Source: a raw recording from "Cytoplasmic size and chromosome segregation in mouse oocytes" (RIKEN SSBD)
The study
The authors artificially reduce or enlarge the cytoplasm of mouse oocytes (halved or doubled), film controls alongside, and ask whether cytoplasmic size affects the spindle, which has no centrosomes, and the chromosomes in meiosis I.

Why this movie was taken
It is one of many raw recordings made to compare oocytes of different cytoplasmic size. Whether this one is halved, doubled or control was not recorded, nor was the stage at the first frame. Left panel: confocal fluorescence, maximum projection of 11 planes 4 µm apart, so depth is lost. Markers are not named: green (EGFP channel) is probably spindle microtubules and magenta (mCherry channel) probably chromosomes, both inferred. Right panel: transmitted light, middle plane only. 0.119 µm per pixel; each panel is 53 µm wide. 200 frames, about 5.03 min apart, 0 to 1000 min; 18 are missing and black. Whole-field jumps are probably the microscope re-centring. Images are smoothed, gamma 0.8, with fixed contrast per channel set for this movie alone, so a weak channel can show mostly background; bleaching is uncorrected. The recording was not selected for its content and may be uneventful.

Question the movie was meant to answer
How do the spindle and chromosomes behave over time in this oocyte, for comparison with oocytes of other cytoplasmic sizes?

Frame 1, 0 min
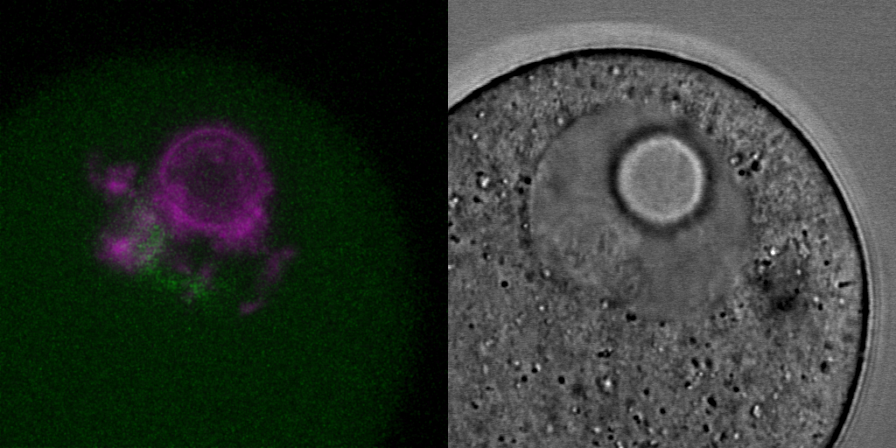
This is a fully grown mouse oocyte at the threshold of meiosis I. Its large nucleus, the germinal vesicle, still shows as a smooth, off-centre region about 26 µm wide in granular cytoplasm, with a compact nucleolus about 10 µm across. The probable chromatin marker rims the nucleolus, the "surrounded nucleolus" arrangement typical of competent oocytes, and also forms separate clumps, consistent with condensing chromosomes.

In other mouse oocytes, rising Cdk1 activity breaks down the envelope. Microtubules then nucleate from many acentriolar organizing centres and chromatin-driven assembly, sort into a bipolar spindle, and align the paired homologs. The spindle moves to the cortex before anaphase and polar body extrusion. Changing cytoplasmic volume alters the supply of spindle components and the dilution of nuclear factors, and the study asks whether that affects spindle form and chromosome alignment.

Here, the probable microtubule marker is diffuse through the cytoplasm, with denser patches beside the chromatin but no spindle. These may be early assembly around organizing centres, with breakdown imminent or just starting; the projection cannot show whether they lie inside or outside the nucleus. The visible curvature suggests a diameter near 60 µm, small for a whole oocyte, but the cropping makes that too uncertain to assign a size group.

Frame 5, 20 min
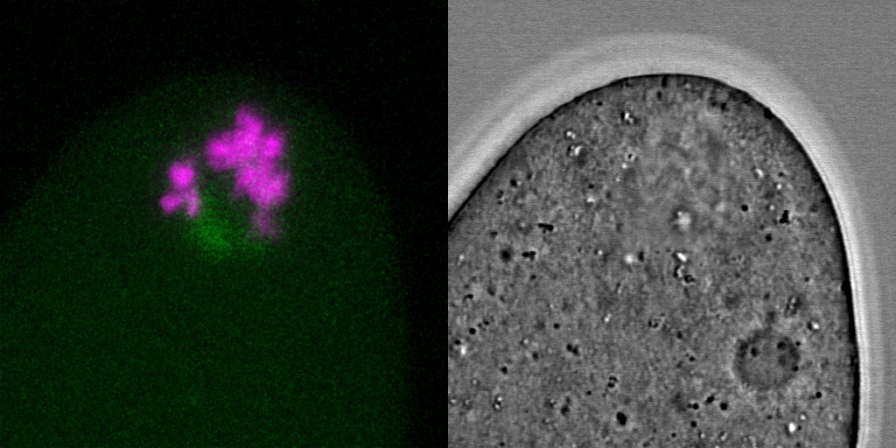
The oocyte has undergone germinal vesicle breakdown and entered meiosis I. The envelope and nucleolus were still distinct at 5 min, although the nucleolus had already shrunk by about a fifth; by 10 min the nucleolus was gone and only a vague, granule-poor area marked the nucleus. This abrupt loss fits Cdk1-driven disassembly of the lamina, pores and nucleolus, mixing nuclear contents into the cytoplasm.

Without the nucleolus to rim, the chromatin collapses into an open cluster and then, by 20 min, into brighter, rounded clumps, probably condensing bivalents still grouped together. Compaction would concentrate the marker and account for the brightening.

The probable microtubules strengthen on the cluster's side facing the cell interior, spreading into the gap between chromosomes, but have no bipolar form. They are probably growing from organizing centres gathered there, with chromatin assisting.

The cell end nearest the chromosomes also becomes narrower, its curvature tightening from that of a circle about 59 µm across to one of about 49 µm; deformation or rotation could explain this. A smooth round body about 8 µm wide, probably a vacuole, comes into focus in the cytoplasm by 15 min.

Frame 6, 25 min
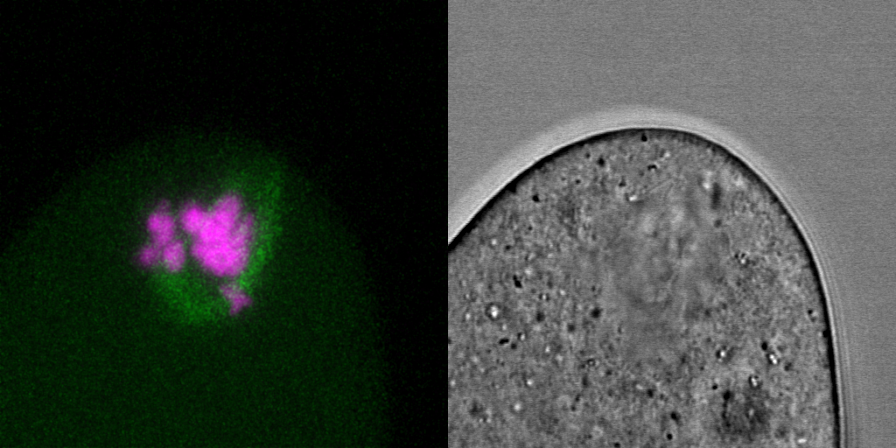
The oocyte is extending microtubule assembly around its chromosomes, from one patch toward a partial shell. Besides the patch on the interior side, which is now broader and more diffuse, the probable microtubule marker forms a new curved band about 14 µm long along the flank facing the side cortex. No pole or long axis is defined. The band probably reflects growth from organizing centres scattered around the former nucleus, aided by chromatin-generated Ran-GTP. Rotation bringing an existing band into view is also possible.

The main bivalent group has become more compact, and its outer edge has retreated about 4 µm from the cell's tip. The smaller group stays nearly fixed relative to the cytoplasm, so this is more than the whole-cell shift, although tilting within the projection could contribute. Microtubules may be pushing or gathering the chromosomes, with contracting actin another possibility. One faint clump remains outside the mass on the interior side, so gathering is incomplete.

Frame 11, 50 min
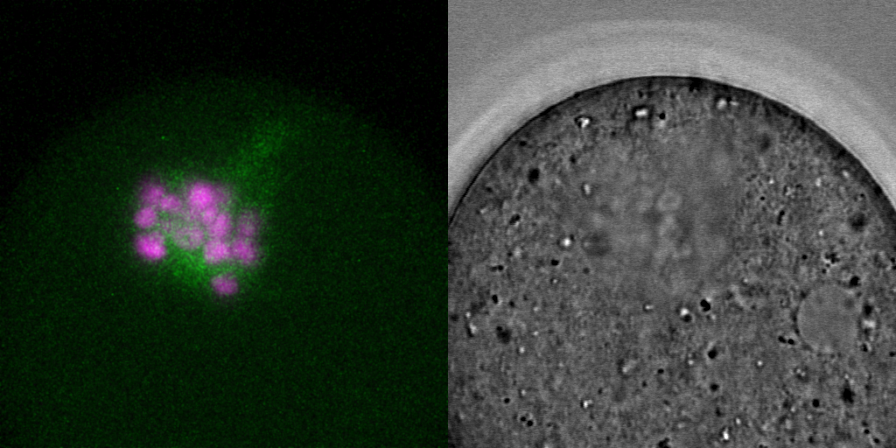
The oocyte is resolving its chromosomes into separate bivalents around a central microtubule mass, a prometaphase-like state. The two clumps seen at 25 min persist until about 35 min, then loosen into at least nine rounded bodies. By 50 min these form an irregular ring about 15 µm across, with the probable microtubule marker filling its centre and interior side. In other mouse oocytes, bivalents are carried to the surface of a growing microtubule ball by motor-driven forces, which probably explains this opening. No bipolar axis is visible yet.

The flank band is not completing a shell, as I suggested: it tapers toward the cortex by 30 min, then becomes diffuse and fades while the central signal persists. Its microtubules may be disassembling or being drawn inward, although tilting could contribute. It borders the granule-poor former nuclear area, so it may follow an old nuclear boundary.

The narrow cell end rounds out again, its outline widening from a circle about 46 µm across at 25 min to about 58 µm, through cortical relaxation, recovery from manipulation or rotation.

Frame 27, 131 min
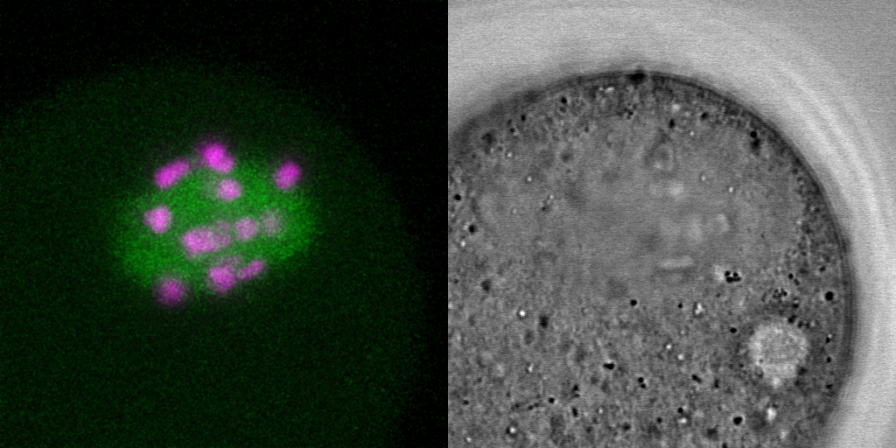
The oocyte turns its microtubule ball into an elongating, probably early bipolar spindle. Until about 90 min the probable microtubule mass grows and brightens while the chromosomes spread outward around it, as a ring about 15 µm across at 50 min and 20 µm at 90 min, with at least 15 bodies resolved. This supports bivalents riding a growing ball's surface. The flank band is gone by 75 min.

From about 106 to 116 min, microtubules begin projecting past the chromosomes on two opposite sides. By 131 min the mass is roughly 24 by 15 µm, with broad ends and no focused poles. Kinesin-5 sliding of antiparallel microtubules probably drives this, as in other mouse oocytes. Several bivalents now look rod-like, many along the long axis, suggesting poleward tension, but they remain scattered, with no metaphase plate.

The granule-poor zone widens beyond the spindle, probably through organelle exclusion. The spindle's centre stays about 18 µm from the nearest cortex, so migration has not visibly begun.

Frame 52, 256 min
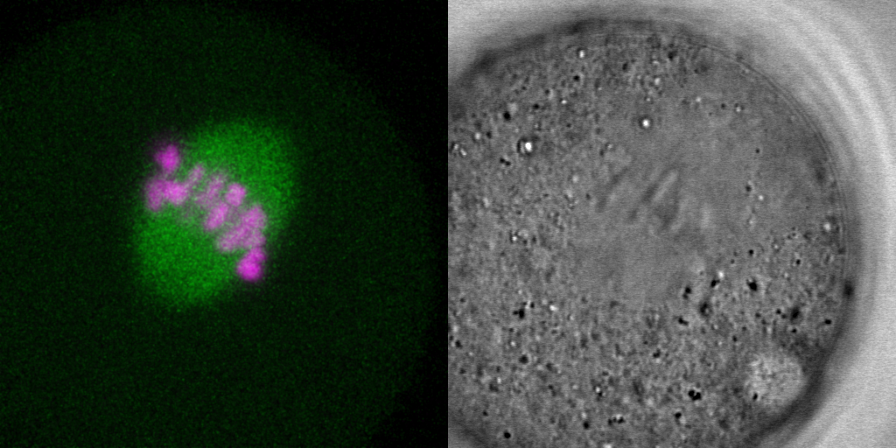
The oocyte has aligned its chromosomes on a bipolar spindle, reaching a metaphase I-like state. By 256 min the bivalents form a ragged plate about 17 µm across, perpendicular to an axis about 24 µm long, and several rod-like ones lie parallel to that axis. This suggests homologs pulled toward opposite poles, with kinetochore attachments and chromosome-arm forces balancing them at the equator; attachment itself is not resolved.

From 151 to 216 min the bivalents stayed broadly spread, over about 11-13 µm along the axis, and the tight plate, about 8 µm deep, appeared only afterward. The spindle also looked rounder at 216 min, so tilt may have hidden earlier alignment. Its ends remain broad, consistent with acentriolar poles. Its axis turns roughly 40°, by spindle or cell rotation, so one pole now faces the nearest cortex, but in projection its centre is about 22 µm away, no closer than before: migration is still not evident.

More of the outline is now visible and fits a diameter near 60 µm. Whole mouse oocytes measure about 70-80 µm in other work (PMC4728387), so this favours, without proving, a halved oocyte.

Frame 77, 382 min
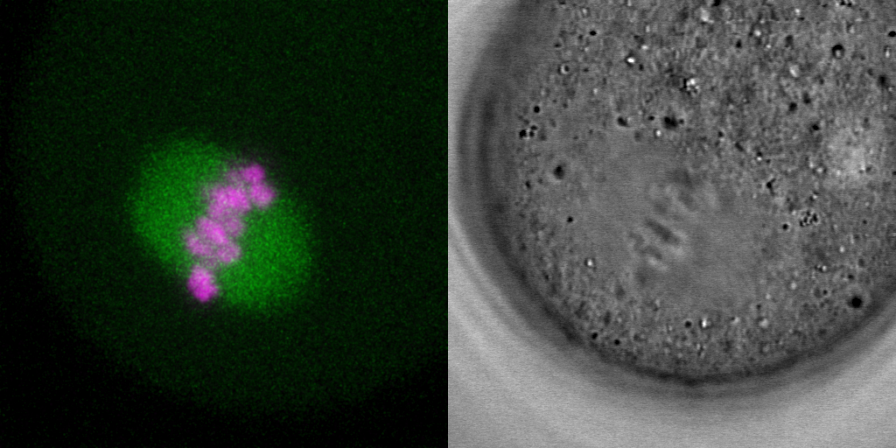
The oocyte is holding its metaphase I-like state about six hours after nuclear breakdown: its spindle stays about 24 µm long and the homologs have not separated. The plate is dynamic. At 276 min the bivalents spread to a zone about 13 µm deep along the axis, some drawn into long rods. The zone narrows by 296 min, loosens slightly at 322 min and is tighter by 382 min. This may reflect unequal poleward pulls and attachments being corrected, although tilt contributes. Bivalents at the spindle's edges stay rounder and brighter, probably under less tension or seen end-on. One sits off the plate at 342 min but is no longer separate at 382 min. Checkpoint signalling and incomplete Cdk1/APC timing probably delay anaphase.

The spindle swings about 40° by 302 min and back by 337 min. It then passes across the middle of the oocyte in projection, about 28 µm from the nearest edge at 347 min, and lies about 20 µm from the opposite cortex at 382 min. Meanwhile its axis turns about 80° in one sense, while the line joining it to the probable vacuole turns about as far in the opposite sense. A simple in-plane turn cannot do this, so the oocyte is probably rolling in depth, carrying spindle and vacuole past on different sides, perhaps with some turning of the spindle in its cytoplasm. This crossing therefore says little about migration.

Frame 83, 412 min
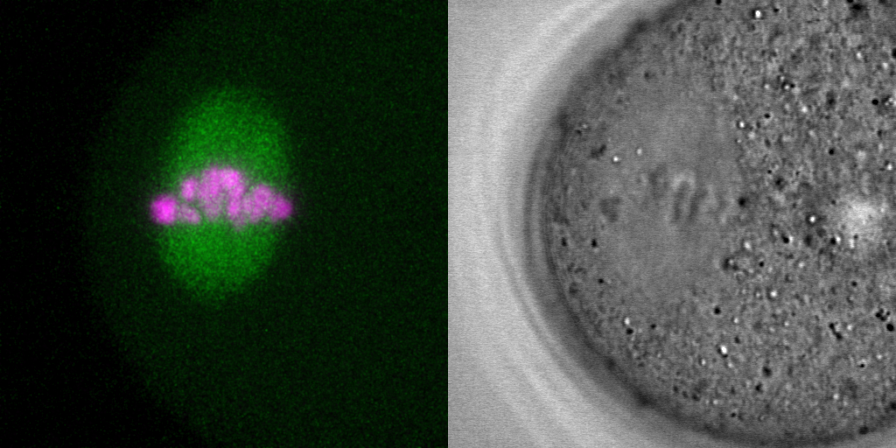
The oocyte stays in its metaphase I-like state while the spindle turns steadily, about 60° in 30 min, with no sign of anaphase. Its axis remains roughly parallel to the nearest cortex throughout, and the same bright bivalent keeps facing that cortex, so the spindle and the surrounding cell probably turn together. The probable vacuole does not follow a simple in-plane rotation: the line joining it to the spindle turns the same way but only about 30°. The cell is probably also rolling in depth, or the spindle is turning within its cytoplasm.

The spindle keeps its length (about 25 µm), consistent with balanced microtubule assembly, sliding and loss. Its plate still flexes: central bivalents bow toward one pole, furthest at about 402 min (roughly 5 µm off the line joining the plate's ends), then partly return. This suggests that poleward forces are still being rebalanced, although tilt contributes.

The spindle centre comes closer to the cortex in projection, from about 20 to 16 µm, mostly after 392 min. Rolling could account for this, since it can turn a depth offset into a visible one, so early migration is possible but not shown.

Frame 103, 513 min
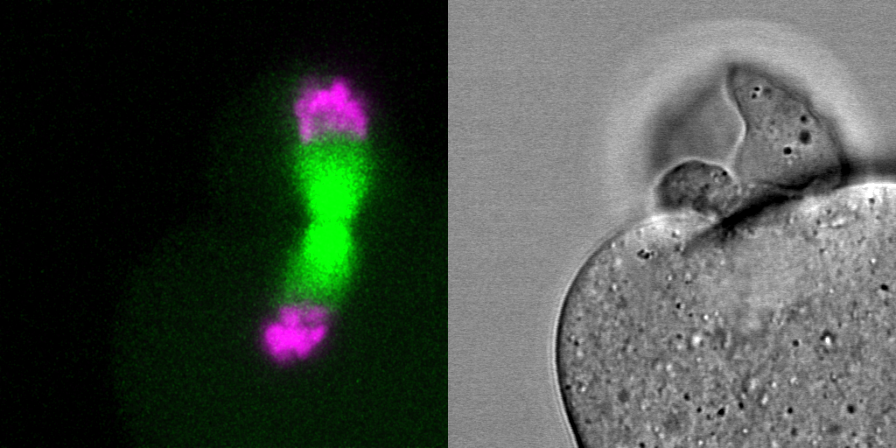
The oocyte has passed from metaphase I through anaphase and is pinching off its first polar body. The bivalents keep loosening and realigning until 492 min, while the spindle slims slightly and comes closer to the cortex, its centre moving from about 16 to 13 µm by 427 min and 11 µm by 472 min. This is the best evidence for migration, although rolling could contribute.

By 497 min, about eight hours after nuclear breakdown, the chromosomes have split into two groups about 10 µm apart, with several bodies still trailing between them. Separase has probably cleaved arm cohesin after APC activation. The groups reach about 22 µm apart by 503 min, and from then no lagging chromatin is visible; the trailing bodies have probably joined their sets. Separation slows to about 27 µm by 513 min.

Anaphase starts with the spindle parallel to a still smooth cortex. By 503 min lobes bulge from the surface, one holding a chromosome set, and the elongating spindle is bent. By 513 min it spans the furrow, so it probably swung into a protrusion. In other mouse oocytes protrusion likewise begins only with anaphase, pushed by formin-driven F-actin, although most spindles start perpendicular (PMC6168559).

The probable microtubules brighten strongly into a central spindle pinched at the furrow, consistent with antiparallel bundling and an early midbody. Final abscission is not shown.

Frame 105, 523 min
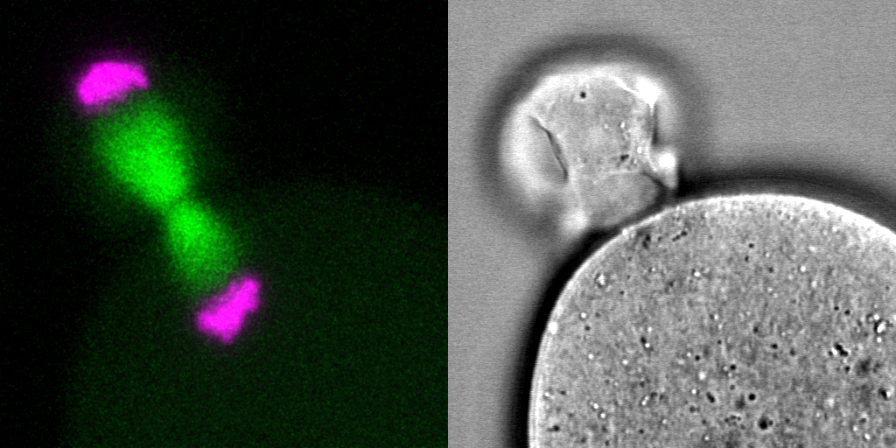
The oocyte is tightening its furrow around the central spindle as the first polar body takes shape, now late anaphase to telophase I. The chromosome sets part only from about 27 to 31 µm by 518 min, then hold that distance, so the fast phase of spindle elongation seems over. The probable microtubules narrow into an hourglass with its waist at the polar body neck, which tightens from about 7 to 6 µm. A thin dark stripe across the waist, clear at 518 min, suggests a forming midbody, whose dense overlap often excludes label. Signal on both sides then dims by about a tenth, probably through microtubule disassembly or spreading as Cdk1 activity falls.

The lobes merge into one body roughly 22 µm wide that is fairly round at 518 min but looks angular again at 523 min, while the oocyte's surface smooths as cortical contraction evens out. Spindle and polar body swing about 35° together, indicating mostly whole-cell rotation. Both chromosome sets compact into bars without forming visible nuclei; one lies at the polar body's far side. The narrow bridge persists, so abscission is unproven.

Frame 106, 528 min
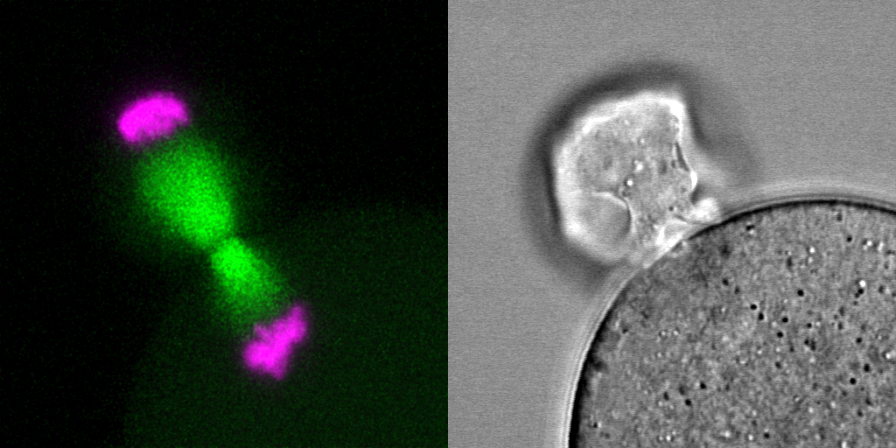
The oocyte is in telophase I, its spindle held by the polar body neck. The chromosome sets stay about 30 µm apart and the spindle keeps its angle, so elongation has stopped; the displacement of oocyte and polar body together is mostly re-centring.

The probable microtubules are reorganizing around the neck. On the oocyte side they are brightest beside the waist and fade toward the chromosomes, and a darker seam at the waist is clearer. This fits stable antiparallel bundles surviving at a maturing midbody while microtubules nearer the chromosomes thin out, though tilt could contribute. The polar body half remains broader. The bridge is continuous across the neck, so cytoplasmic separation is unproven.

The polar body still looks angular, with a smooth, granule-free pocket bulging near the neck, probably a bleb pushed out by cortical actomyosin tension, though the focal plane has shifted. Its chromosomes form a smooth crescent, while the oocyte's set stays ragged and condensed, with no nucleus forming, as expected before meiosis II.

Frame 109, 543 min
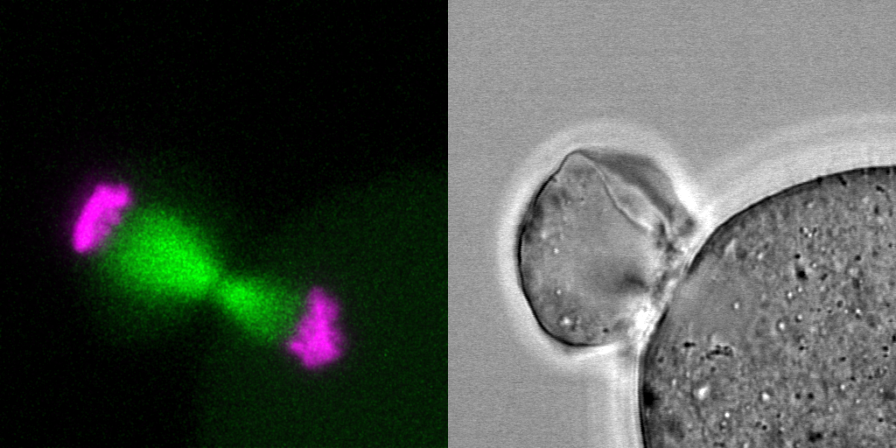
The oocyte stays in telophase I, its central spindle still held at the neck, while the polar body surface relaxes. The probable microtubule marker is concentrated beside the neck at 533 min; by 543 min that peak on the oocyte side has dimmed by about a tenth and both halves have blurrier edges. The dark seam persists, and the waist stays about 4.5-5 µm wide, so the midzone has not clearly begun to disassemble; slight microtubule loss, defocus or tilt could explain the dimming. A faint bridge still crosses the neck, so abscission remains unproven. The chromosome sets are no farther apart; the small drop from about 31 to 29.5 µm is within what tilt could cause.

The polar body's outer side becomes smoothly curved. The granule-free pocket is gone, and a different clear, folded pocket lies on the opposite flank, suggesting changing blebs as cortical tension evens out. Spindle and polar body swing the same way (spindle about 35°), mostly whole-cell rotation.

The oocyte's cytoplasm is granule-poor beneath the neck, probably where the spindle remnant and cortical actin exclude organelles. Its chromosomes remain ragged and condensed, with no nucleus forming.

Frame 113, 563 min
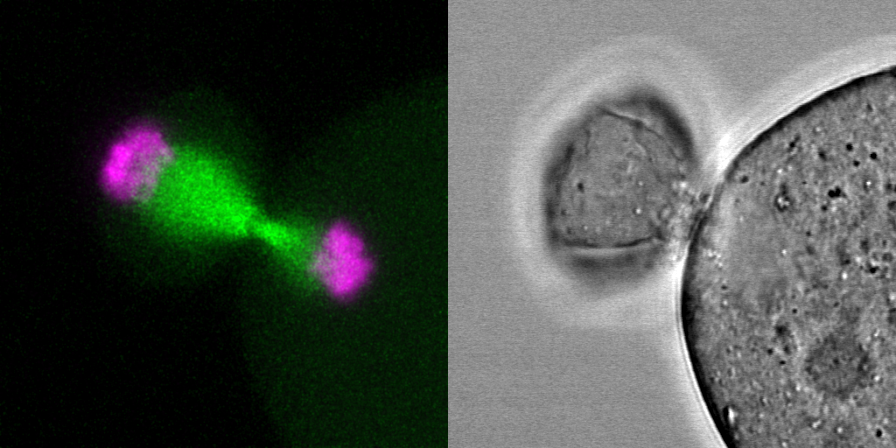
The oocyte is still in telophase I, condensing its central spindle into a thin bundle at the polar body neck. On the oocyte side, the probable microtubules narrow from a flared cone to a slender stalk by 558-563 min, and the waist tightens from about 4.5 to 3.6 µm, while the polar body half stays broad. Outer microtubules are probably being lost while midbody bundles persist. By 563 min signal runs almost continuously through the neck, leaving abscission unproven.

The chromosome sets move from about 29 to 27 µm apart. The polar body's set opens from a bar into a broader body with a fainter spindle-facing side, as a disc or ring would when seen obliquely. The probable vacuole passes through focus and blurs again as the polar body defocuses, so out-of-plane rolling probably explains much of both changes. The oocyte's set looks smoother and more compact, perhaps clustering before meiosis II; no nucleus is evident.

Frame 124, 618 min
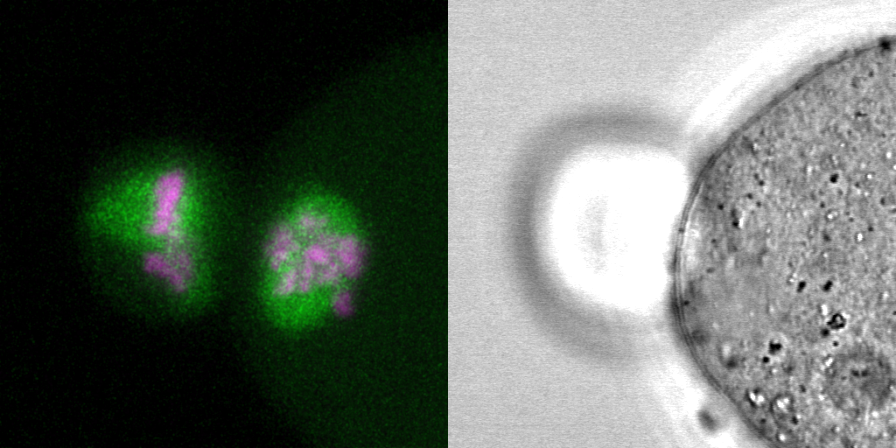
The oocyte has left telophase I and is building its meiosis II spindle without visibly re-forming a nucleus. The probable microtubule bridge thins to a thread at the neck at 573 min and is broken by 578 min. The polar body has become a smooth sphere about 23 µm wide, still touching the oocyte. This fits midbody disassembly and probable abscission, though a thin membrane link could persist.

As the old spindle clears, the oocyte's chromosomes loosen into separate bodies, so the clustering I suggested at 563 min did not continue. By 588-593 min they ring new microtubules, which brighten into an ovoid mass about 18 by 13 µm by 618 min. Rebounding Cdk1 activity probably drives this assembly. The chromosomes remain scattered, one at the edge, so this is prometaphase II-like. The mass lies close beneath the cortex.

The polar body also reorganizes: microtubules grow on the far side of its chromosomes from 593 min, and by 618 min they flank a bar and a separate clump. It probably shares the M-phase state, although rolling complicates its shape.

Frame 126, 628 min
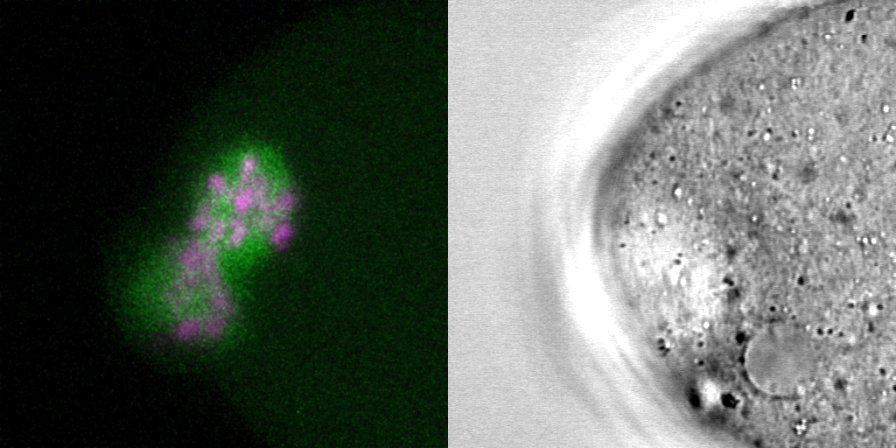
The oocyte remains prometaphase II-like, and the apparent merging of its chromosomes with the polar body's is most likely caused by rolling. The polar body leaves the middle plane and comes to overlap the oocyte, while the vacuole sharpens. The distance between the two chromosome sets falls in projection from about 17 to 12 µm, and the line joining them swings by roughly 70°. The oocyte's outline stays intact, so nothing suggests fusion.

The oocyte's chromosomes now resolve into roughly ten discrete bodies scattered over the probable microtubule mass. They may be spreading on its surface as they did in meiosis I, though a new viewing angle could separate them too. The mass has not clearly grown, and it shows no definite poles or plate; one chromosome stays at its inward edge.

The polar body's chromatin opens from a bar and clump into an irregular ring about 12 µm long, with microtubules inside and on its outer side. The separate clump at 618 min was therefore probably part of one ring or disc seen obliquely.

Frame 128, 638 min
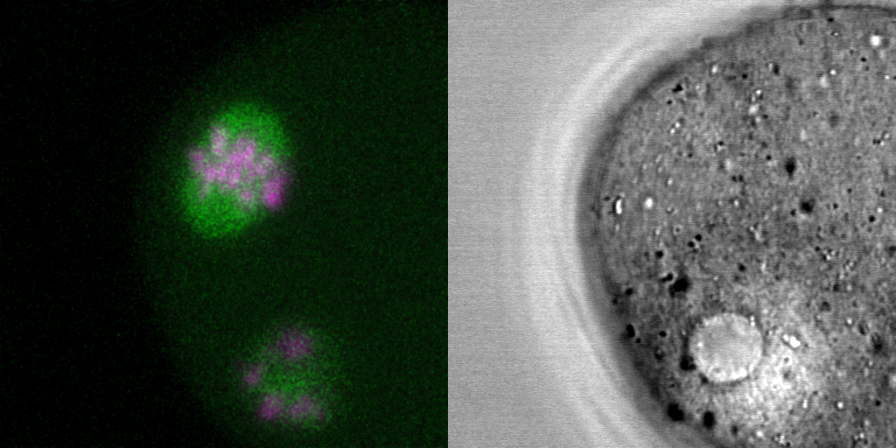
The oocyte appears to be organising its meiosis II spindle into a bipolar form, with chromosomes starting to gather near its middle. The probable microtubule mass stays about 16 by 12 µm. By 638 min its chromosomes, more evenly spread at 628 min, form a ragged band about 8 µm deep across it, with microtubules extending beyond on both sides. Motor-driven sorting and chromosome congression probably underlie this, although a new viewing angle could tighten the band. One bright chromosome remains at the edge, so this is not yet metaphase II. In projection the long axis runs roughly parallel to the nearby cortex, the orientation usual for mouse meiosis II.

The polar body's chromatin separates clearly from the oocyte's, from about 12 to 25 µm apart, supporting earlier overlap rather than fusion. The spindle and probable vacuole stay about 21 µm apart, so the polar body may also be sliding over the oocyte, not just rolling with it. Its chromatin now appears as about four faint clumps around a weak microtubule patch, probably the same ring tilted or deeper.

